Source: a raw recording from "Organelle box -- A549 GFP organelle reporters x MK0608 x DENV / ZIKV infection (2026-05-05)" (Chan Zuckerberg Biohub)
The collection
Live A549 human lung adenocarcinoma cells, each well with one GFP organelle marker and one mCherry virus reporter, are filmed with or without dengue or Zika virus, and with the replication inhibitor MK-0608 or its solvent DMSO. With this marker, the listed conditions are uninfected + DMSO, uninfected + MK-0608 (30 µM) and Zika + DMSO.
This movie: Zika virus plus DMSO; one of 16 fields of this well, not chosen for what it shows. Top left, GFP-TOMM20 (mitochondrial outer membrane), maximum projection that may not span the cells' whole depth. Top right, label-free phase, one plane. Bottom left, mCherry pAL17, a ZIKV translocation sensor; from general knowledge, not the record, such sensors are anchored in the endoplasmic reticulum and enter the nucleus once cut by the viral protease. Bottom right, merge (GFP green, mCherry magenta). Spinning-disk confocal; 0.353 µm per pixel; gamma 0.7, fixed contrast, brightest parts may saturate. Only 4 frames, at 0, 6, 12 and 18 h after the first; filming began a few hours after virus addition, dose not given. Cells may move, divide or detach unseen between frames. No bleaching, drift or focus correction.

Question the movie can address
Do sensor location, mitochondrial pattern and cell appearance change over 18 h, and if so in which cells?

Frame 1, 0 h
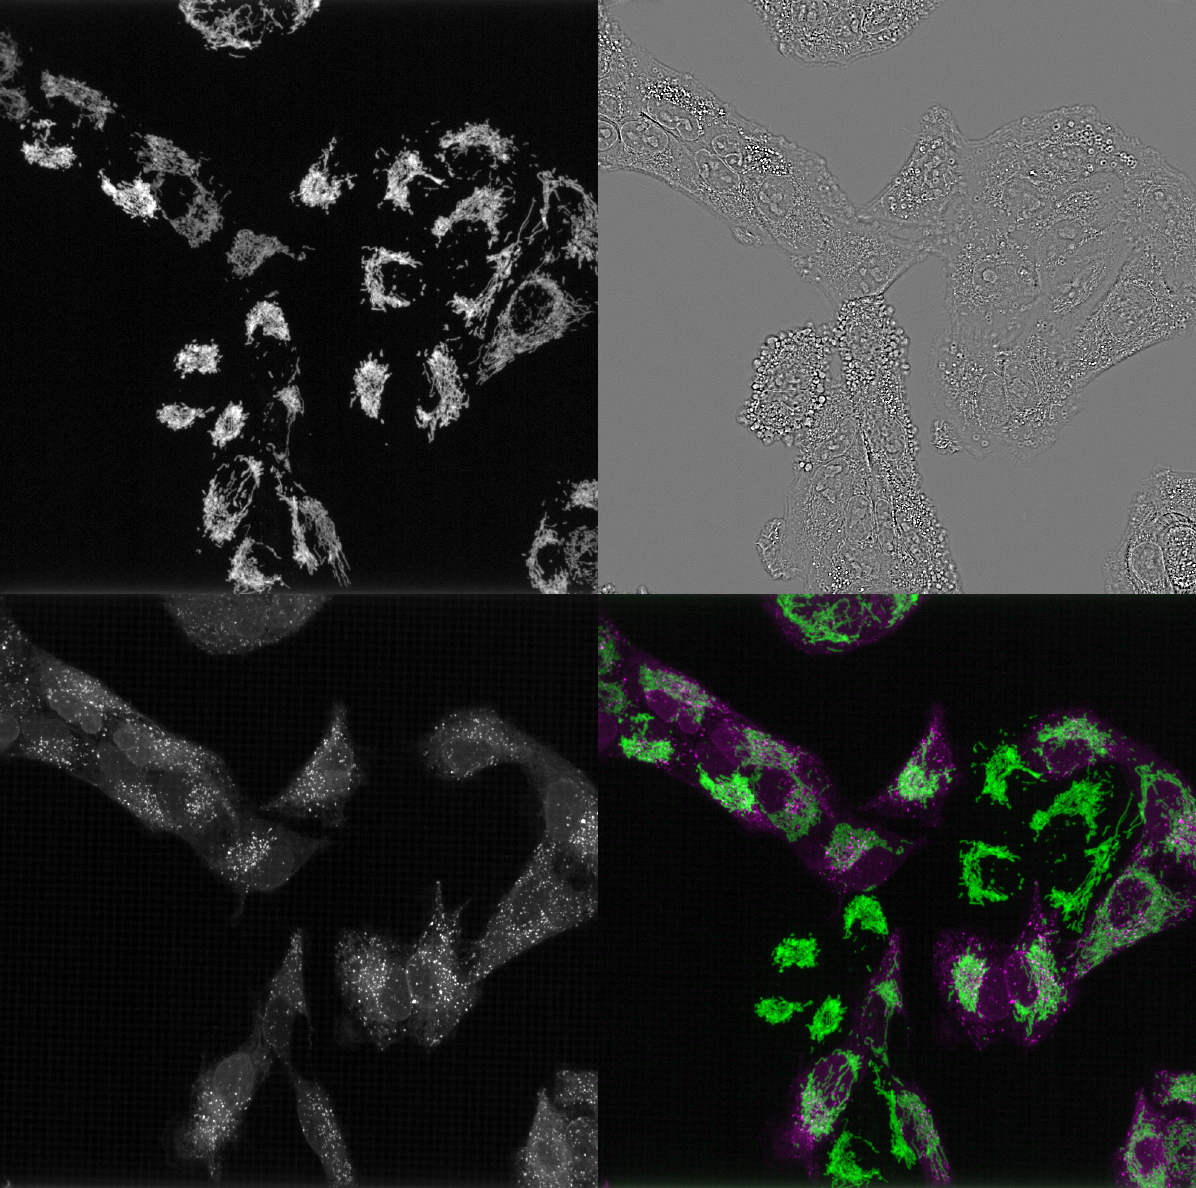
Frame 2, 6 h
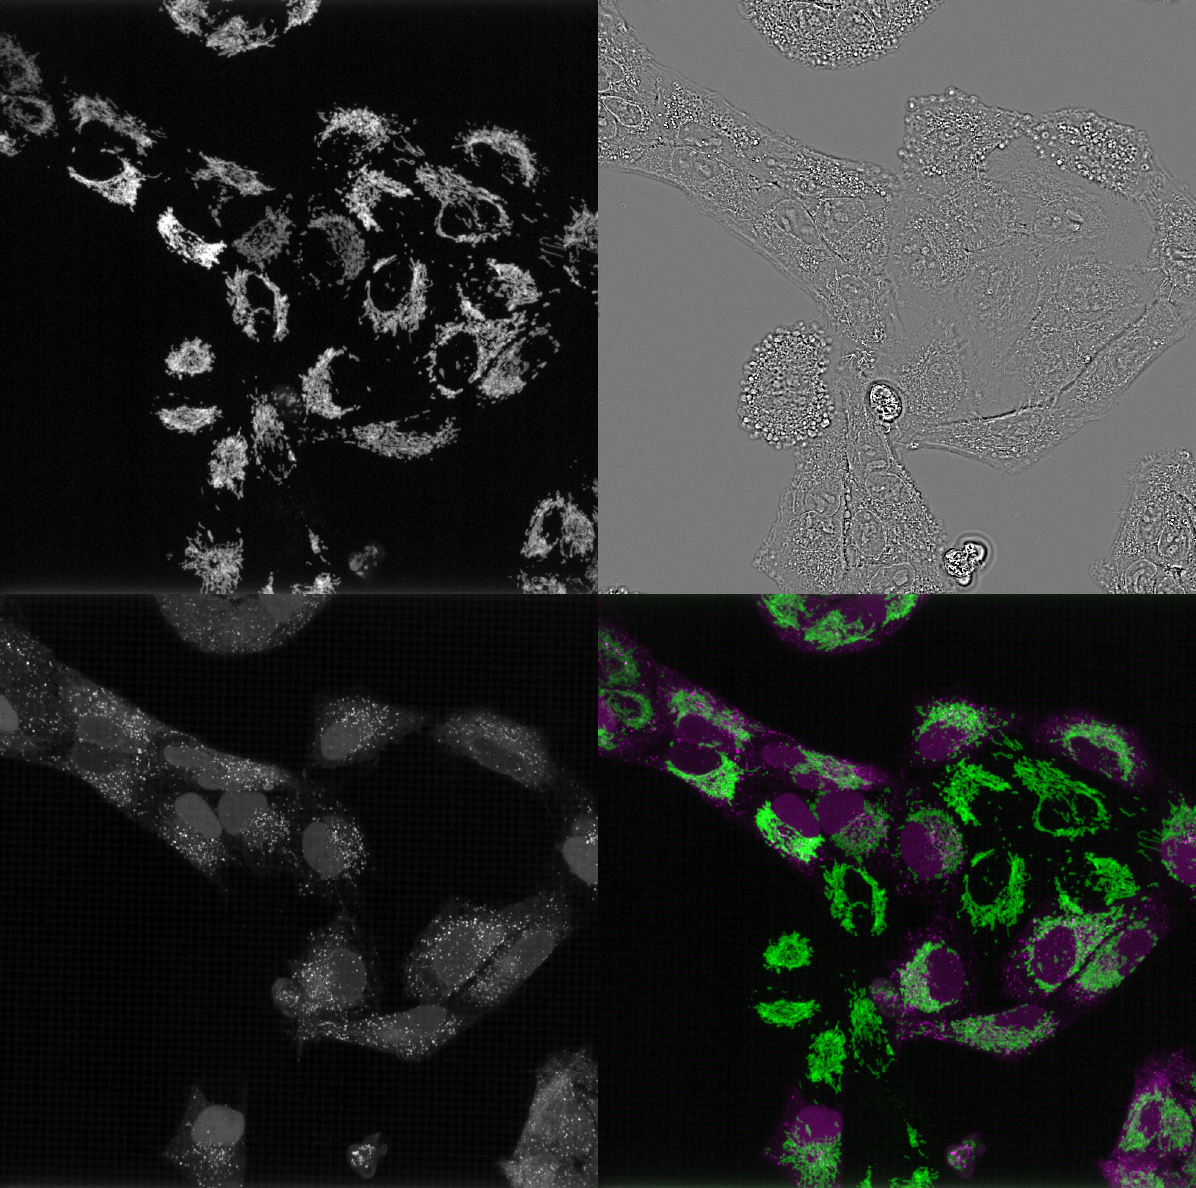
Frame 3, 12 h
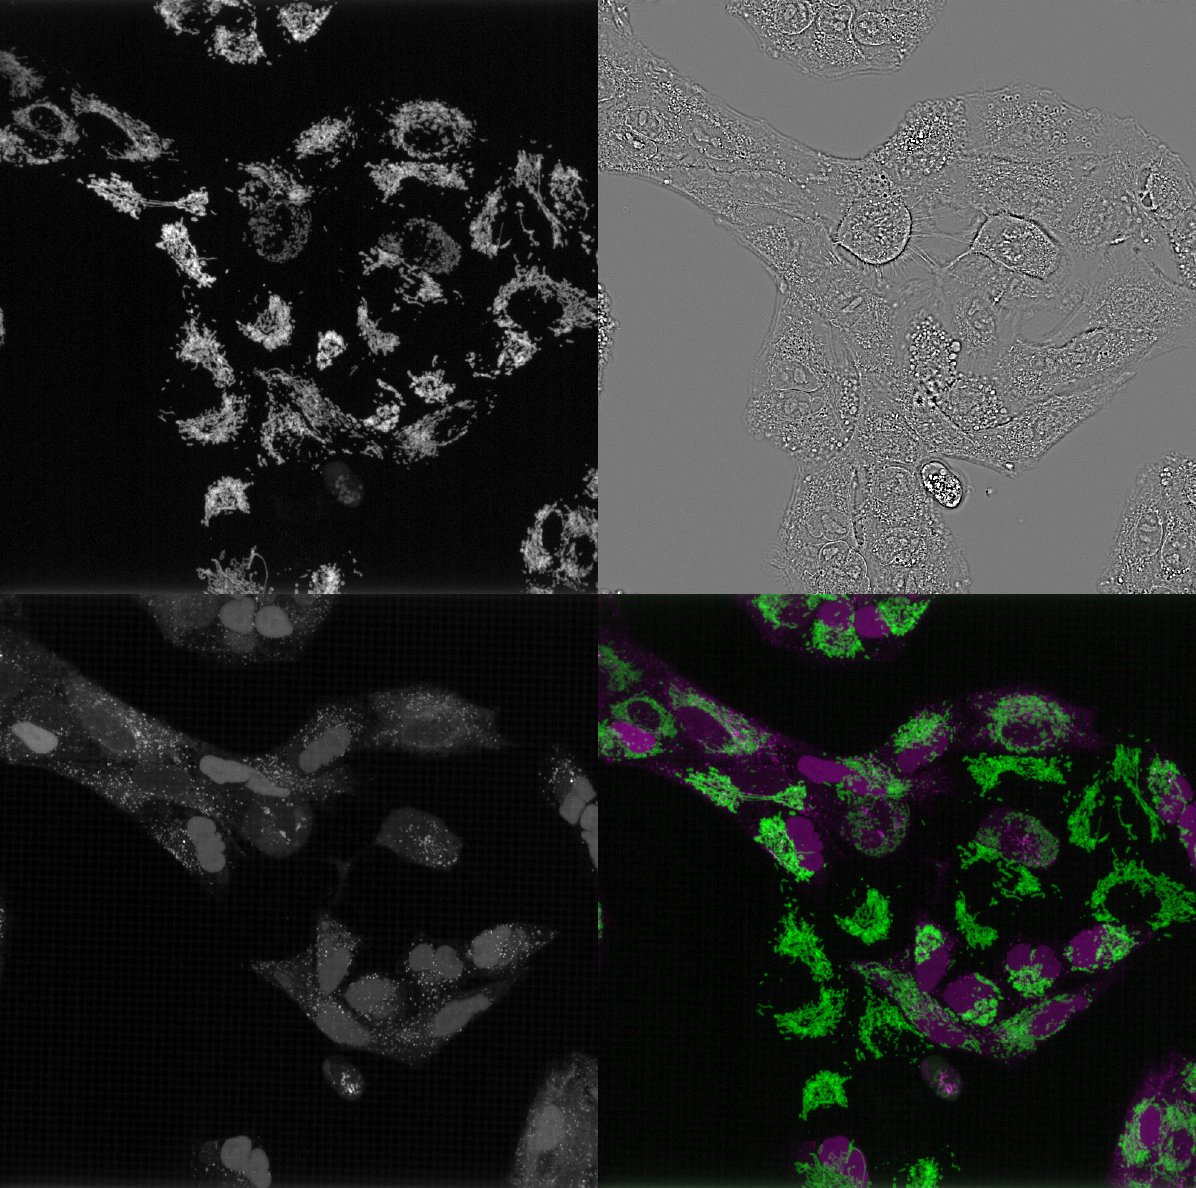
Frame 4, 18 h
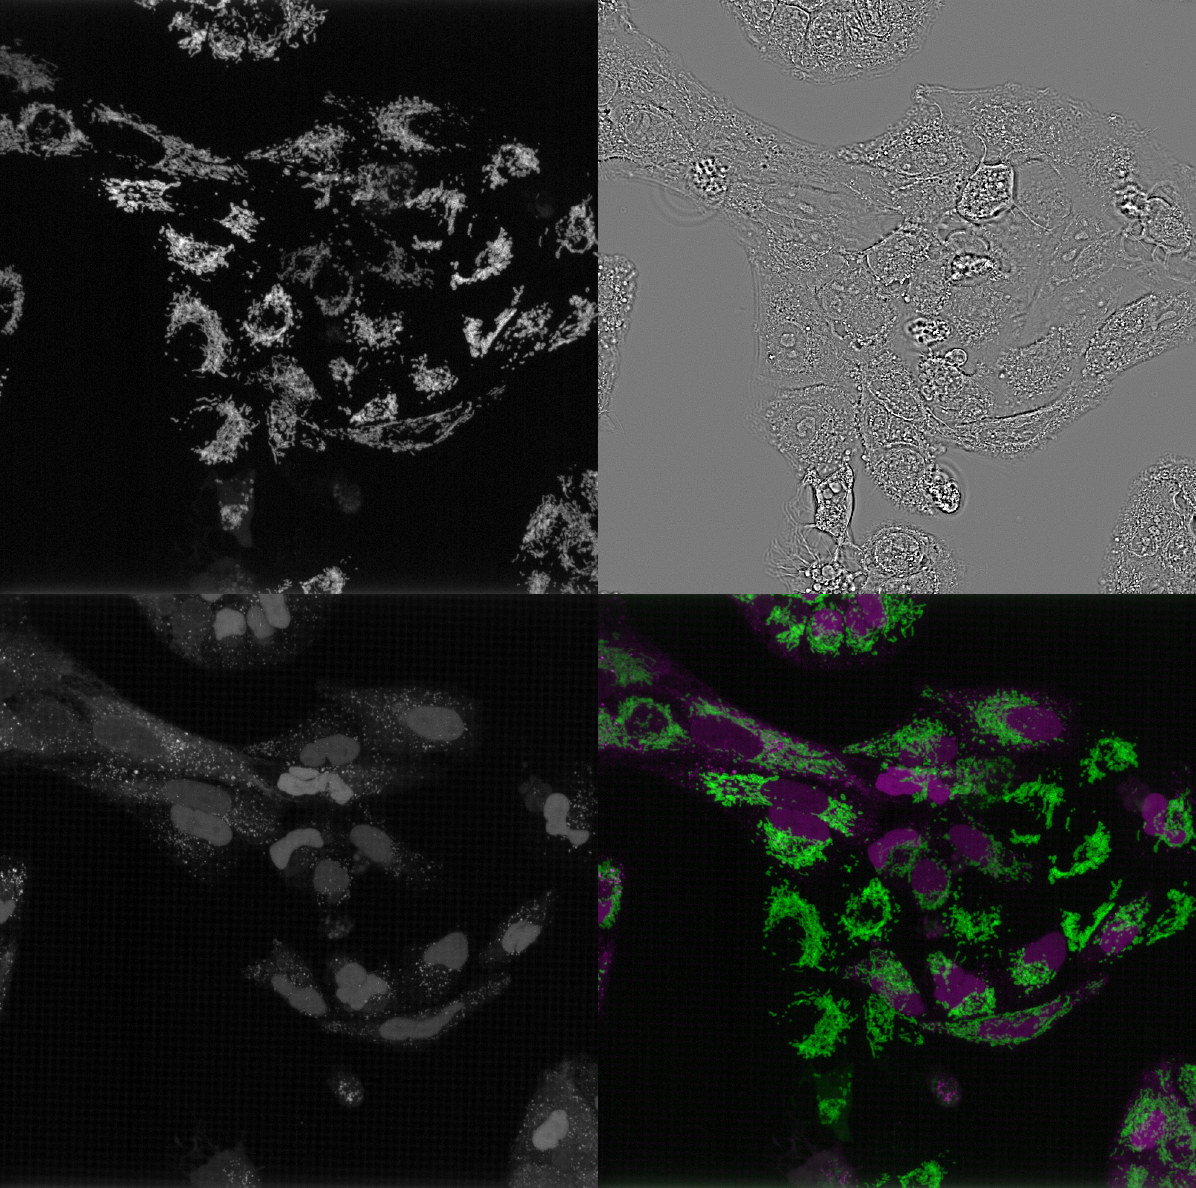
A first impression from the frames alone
Sensor-filled nuclei become lobed, kidney-shaped or clustered after translocation. Seen: most filled nuclei at 6 h are smooth ovals. At 12 and 18 h several are bean-shaped, lobed or tightly paired, and in some lower-island cells a compact mitochondrial clump lies against the nucleus. Earlier notes record the same in a second Zika field and mostly oval nuclei without virus. Known: Zika replication membranes gather beside the nucleus in A549 cells. Inference: a growing juxtanuclear compartment may indent the nucleus after protease becomes active. Binucleation, overlap or vacuole pressure could look the same.

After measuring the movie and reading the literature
Some sensor-filled Zika nuclei become notched; cause unproven
In one well of Zika-infected lung cells, at least 4 of 10 nuclei followed by hand went from smooth to bean-shaped, notched or scalloped over 6 hours, but others stayed smooth, uninfected cells also have lobed nuclei, and an excess caused by the virus was not proven.

The control that would settle this could not be made. Uninfected nuclei do not fill with sensor, automatic outlining of them failed, and scoring by eye gave about 10 of 52 already lobed, paired or fragmented. Against 13 of 38 filled Zika nuclei with solidity below 0.93 at 18 h that is not significant (p=0.14, unlike methods). A virus-caused excess is therefore unproven.

What is seen is still real. In the main movie filled nuclei are mostly smooth at 6 h and several are scalloped, kidney-shaped or bilobed later. The measured share is 6 of 9 there, 4 of 13 in F4_9 and 3 of 16 in F4_1, all one well; two of the 13 are merged pairs. F4_1 matches the uninfected rate. The share did not rise between 12 h (5 of 17) and 18 h. Of 10 nuclei followed by position and chosen partly for changing, four fell below 0.93 within 6 h; five changed little or not at all and one could not be measured cleanly.

Could image handling do this? The GFP is a maximum projection that may not span the cell; whether the mCherry panel is projected is not stated. Projection can fuse overlapping nuclei into lobed outlines, tilt can make a flat nucleus look bent, and mitochondria above or below a nucleus can seem to lie in a dent. Larger segmented objects were less solid (rho -0.45, p=0.005), as merging predicts. Median filtering and gamma do not create isolated kidney shapes, and solidity was unrelated to sensor brightness, but puncta inflated some earlier outlines. Four time points leave divisions and swaps of identity unseen.

The cause is untested. Mitochondria lie in many dents, but TOMM20 enrichment that passed against a plain ring (p=0.02) failed against a matched in-cell ring (p=0.18), and sensor puncta were not enriched (p=0.67). One F4_9 nucleus was lobed at 12 h before clearly filling, and some outlines there were notched at 6 h, so 'after translocation' is not general.

The nearest paper opened, PMC13288479, shows Zika replication vesicles gathered on one side of the nucleus at the microtubule-organizing centre in A549 cells. Indentation by that compartment is my leading reading, at about 40%, with baseline irregularity close behind at 32%. What is left as new is a live time order in four selected nuclei. Measuring solidity on the archive's virtual nuclear stain in infected and uninfected fields, blind and over time, would decide whether there is an excess; lamin, dsRNA and vimentin staining in 3D would test the cause.

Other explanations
1. Baseline A549 irregularity or migration/crowding made visible by filling, about 32%. For: about 10/52 uninfected nuclei lobed or multipart in poorer contrast, which hides notches; F4_1 at 3/16 matches. Against: main field 6/9; four smooth-to-notched changes, but no uninfected nucleus was followed, so such changes may be normal.
2. Pre-death shrinkage or loss of spreading, about 13%. For: areas fall (a 2016 to 1612 px, c 1893 to 1132 px, the first partly inflated by puncta); vacuolated cells in phase. Against: smooth nuclei d and F4_9 g shrink too; small nuclei were not the less solid ones (rho -0.45 with area).
3. Abnormal division or multinucleation, about 8%. For: cloverleaf and fragmented forms; mitotic catastrophe reported in infected neural progenitors (abstract); divisions can hide in 6 h gaps. Against: does not explain single bean shapes.
4. Overlap, merging or projection, about 7% as the main cause. For: a check items 14 and 21, top-edge patch, area correlation. Against: isolated kidney nuclei.

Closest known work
Nearest opened: PMC13288479 (passages). Same: A549, Zika, replication vesicles clustered on one side of the nucleus at the MTOC, vimentin cage. Differs: immunostained fixed cells; passages read do not describe nuclear shape. Left as new: only a live time order of notching relative to a protease sensor, in four hand-picked nuclei.
PMC8699624 (opened, keyword search for kidney, indent, lobed, nuclear shape: no match): toroidal Zika viroplasm organised by microtubules.
PMC13517270 (opened, passages): NS3 alone builds a juxtanuclear compartment; no nuclear deformation in passages read.
Not opened, abstracts only: PMC3447744, cytomegalovirus kidney-shaped nucleus round a juxtanuclear compartment; PMC11647624, vimentin at nuclear concavities in cancer cells without virus; PMC7354628, Zika protease alters nucleoporins; PMC9093132, Zika mitotic catastrophe.

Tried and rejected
Local-contrast threshold: merged nuclei with cytoplasm. Multi-threshold components unfiltered: opposite trend (0.867 at 6 h to 0.931 at 18 h), discarded because 6 h outlines take in cytoplasm. Polar tracing: medians 0.925, 0.925, 0.928 uninfected and 0.938, 0.930, 0.940 Zika, that is, no lower solidity in Zika; discarded because control outlines followed noise and real kidney notches were smoothed over. Not run: blinded scoring, following uninfected nuclei over time, the archive's virtual nuclear stain (not supplied). F3_15 could not be opened (limit).

